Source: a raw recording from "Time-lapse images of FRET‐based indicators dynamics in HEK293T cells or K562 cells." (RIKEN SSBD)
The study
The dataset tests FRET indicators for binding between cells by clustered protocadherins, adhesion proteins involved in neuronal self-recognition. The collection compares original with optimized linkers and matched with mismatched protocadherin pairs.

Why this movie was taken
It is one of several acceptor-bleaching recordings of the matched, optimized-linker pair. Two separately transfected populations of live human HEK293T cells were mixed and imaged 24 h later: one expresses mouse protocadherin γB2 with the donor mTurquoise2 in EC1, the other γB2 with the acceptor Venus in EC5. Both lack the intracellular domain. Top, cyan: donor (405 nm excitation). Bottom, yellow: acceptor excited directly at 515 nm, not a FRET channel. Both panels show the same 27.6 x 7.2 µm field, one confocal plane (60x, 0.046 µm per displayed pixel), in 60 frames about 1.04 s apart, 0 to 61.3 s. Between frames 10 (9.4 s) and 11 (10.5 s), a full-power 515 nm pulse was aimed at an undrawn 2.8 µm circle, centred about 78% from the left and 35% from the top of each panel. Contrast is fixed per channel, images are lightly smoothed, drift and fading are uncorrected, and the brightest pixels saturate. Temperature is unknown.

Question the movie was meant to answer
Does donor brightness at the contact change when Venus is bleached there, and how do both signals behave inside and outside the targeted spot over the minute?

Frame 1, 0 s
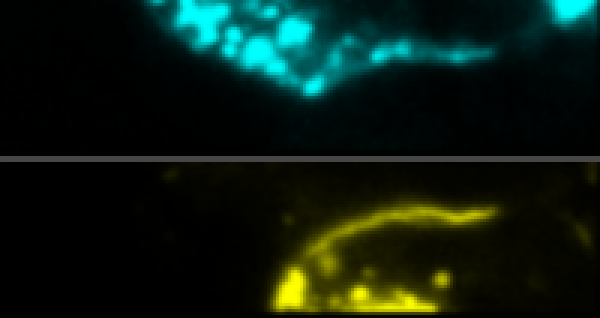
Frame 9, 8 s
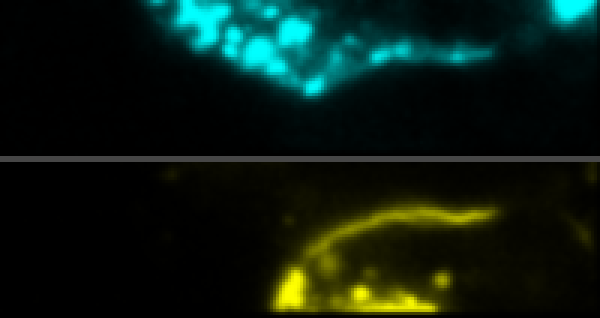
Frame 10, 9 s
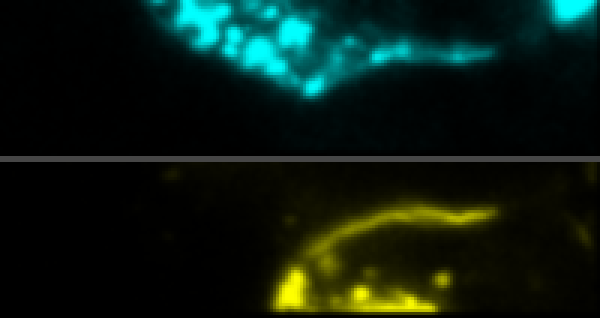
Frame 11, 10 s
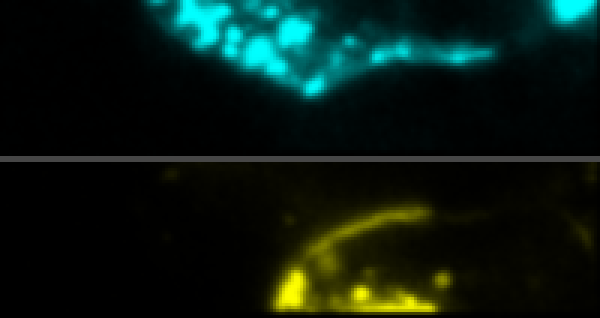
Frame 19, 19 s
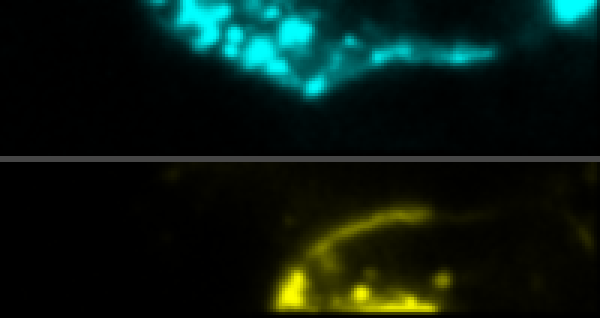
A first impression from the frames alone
Slow imaging bleaching of Venus gives a second, gentler acceptor-bleaching test in the same contact. Outside the spot, junctional Venus falls gradually to about half. If Venus quenches mTurquoise2 there as strongly as in the spot, and the donor gain scales roughly with Venus loss as along the pulse edge, donor summed across the untargeted contact should creep up by roughly 15% over the minute. The frames show donor between the patches filling into a more continuous line while the patch cores weaken, so a slow rise could be hidden by redistribution. Before the pulse, Venus lost about a tenth and far-end donor rose a few percent, close to the roughly 3% the same proportionality predicts. A matching rise would support unquenching without the full-power pulse. Its absence would mean that donors there are mostly unpaired or intracellular, or that donor loss masks the gain.

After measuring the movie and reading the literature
Slow Venus fading brings no clear donor rise
Imaging light slowly bleached the acceptor outside the targeted spot to about 60%, but in this one contact the donor there did not brighten as predicted, while 4 of 5 sister movies showed small rises that cannot be told apart from drift without controls.

What cannot be tested comes first. No donor-only contact, mismatched pair, 405-only recording or focus series was available, so no slow donor change here can be assigned to unquenching.

Two cells meet through γB2 protocadherin, one carrying a cyan donor, the other the acceptor Venus. Bleaching Venus in a spot releases quenched donor. The reader asked whether imaging light, which slowly bleaches Venus everywhere, repeats that test along the rest of the contact.

The Venus loss is real: outside the spot it falls to 0.585. Venus away from the contact fades too and the spot does not refill, so this is imaging bleaching.

In this one contact the donor does not follow. The spot gained 31-32% for 88% Venus loss. The rest should then gain about 9% after the pulse; 9 bins average -3.3±1.9%, and 3 rise. Subtracting the spot's own trend leaves about 0 to -3.5%, depending on window width. The patch-poor part is nearly flat, but with a narrow window and that correction it reaches about +8%, near prediction. The reader's pre-pulse rise exists in the future spot (+4.3±1.3%), not in the untargeted stretch (+0.2±0.8%).

An instant comparison agrees. Beside the spot, Venus steps down 13.7% at the pulse while donor steps up 0.9%, against 4.9% predicted. Slow drift cannot explain this. My leading guess is more unpaired or intracellular donor there, plus moving patches that lose light. Against it, a patch inside the spot was quenched, gaining more donor per column than smooth membrane. I therefore hold it at about 45%, with hidden unquenching close behind.

Of 5 other movies, 4 show small rises outside the spot: +3.9, +7.5, +8.7 (two bins only) and +2.7%, against +6.0, +6.0, +7.5 and +3.1% predicted; the fifth shows -1.0% against +4.0%. Spots with almost no Venus left drift by -8 to +3%, as large as these rises. Subtracting that drift erases most of one rise and inflates two beyond prediction. The sister movies are thus compatible with the reader's idea but do not demonstrate it.

The source paper reports only the bleached region in the passages read, and its efficiencies match mine. The nearest opened paper, PMC2571114, states the proportional correction for partial acceptor bleaching, valid for at most one acceptor per donor. The principle is known; the test did not work clearly in this contact.

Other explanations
1. Unquenching present but hidden by defocus, drift or donor bleaching (about 35%). For: contact shifts about 0.9 px and broadens (spot sigma 2.2 to 2.5 px); at ±2 px the spot itself loses about 5-8% and correcting the patch-poor gap gives about +8%, near prediction; spots with almost no Venus left drift by -8 to +3% among movies, as large as the effect sought. Against: at ±4 and ±6 px the main spot is nearly flat (-1.3, +0.4%), and it does not explain the weak response at the pulse.
2. Several acceptors per donor make early Venus loss nearly silent (about 7%). For: donor gain lags Venus loss at the left pulse edge here and at both edges in 190214_04; partly in 190214_06. Against: lag differs between left and right edges, consistent with a channel offset; 190220_03 is near linear by loss bin; sharing predicts milder curvature (inference).
3. Part of the lost Venus light is unpaired or out of focus (about 10%). For: haze near the spot fell to 0.78 at the pulse, and it fits the weak flank step. Against: contact Venus is a sharp line.
4. Lateral flow of Venus into the spot: rejected; no refilling, and Venus fades elsewhere.

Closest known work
PMC2571114, AccPbFRET (opened by passages), nearest for the principle: corrects for partial acceptor bleaching and donor bleaching, citing van Munster et al. that mean FRET efficiency is proportional to remaining acceptor if bleaching is indiscriminate with at most one acceptor per donor. Same proportionality; differs in using a deliberate bleach, not slow imaging bleaching at protocadherin contacts.
PMC8593154 (opened): same constructs and assay; reports only the pulsed region.
PMC5607329 (opened by passages): warns that unequal bleaching in time-lapse gives false FRET changes; no contacts.
PMC8160235 (opened by passages): acceptor photobleaching of multi-protein complexes; no slow test in passages read.
PMC5106212 (search result only): γB2 trans-homodimer structures; no FRET.
Left as new: only the measurement outside the spot in these movies, which is inconclusive.

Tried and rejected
Gaussian-plus-haze fits: unstable in the gap (area +64%; narrower gap 116-121 noisy at about +2% against frames 6-10, up to +6%), not used for the gap; the fitted spot area stays flat after its step (1.32 to 1.34) while the patches lose about 10%. Donor-only pixels as a bleaching control: last frames 0.81 to 1.10 because organelles move, unusable. Pulse-edge slope as calibration: curved and offset between channels, so in-spot k was used. Pre-pulse test pooled over six spots: donor about +1.3% against about +2%, too noisy. Whole-movie totals gave gain per loss -0.10 (main), 0.25, 0.30, 0.41, 0.11, 0.01, against k of 0.36, 0.45, 0.34, 0.33, 0.19, 0.22; my first count of 3 of 5 from these was replaced by the binned post-pulse count of 4 of 5. Positive control: the same measurement finds the in-spot step of about 32%.
Data handling: smoothing, fixed contrast, single plane and uncorrected drift could produce or hide changes of a few percent, as drift in Venus-free spots shows. They cannot produce the Venus fall to 0.585. Frame differences are even apart from the pulse, with no sign of splicing.

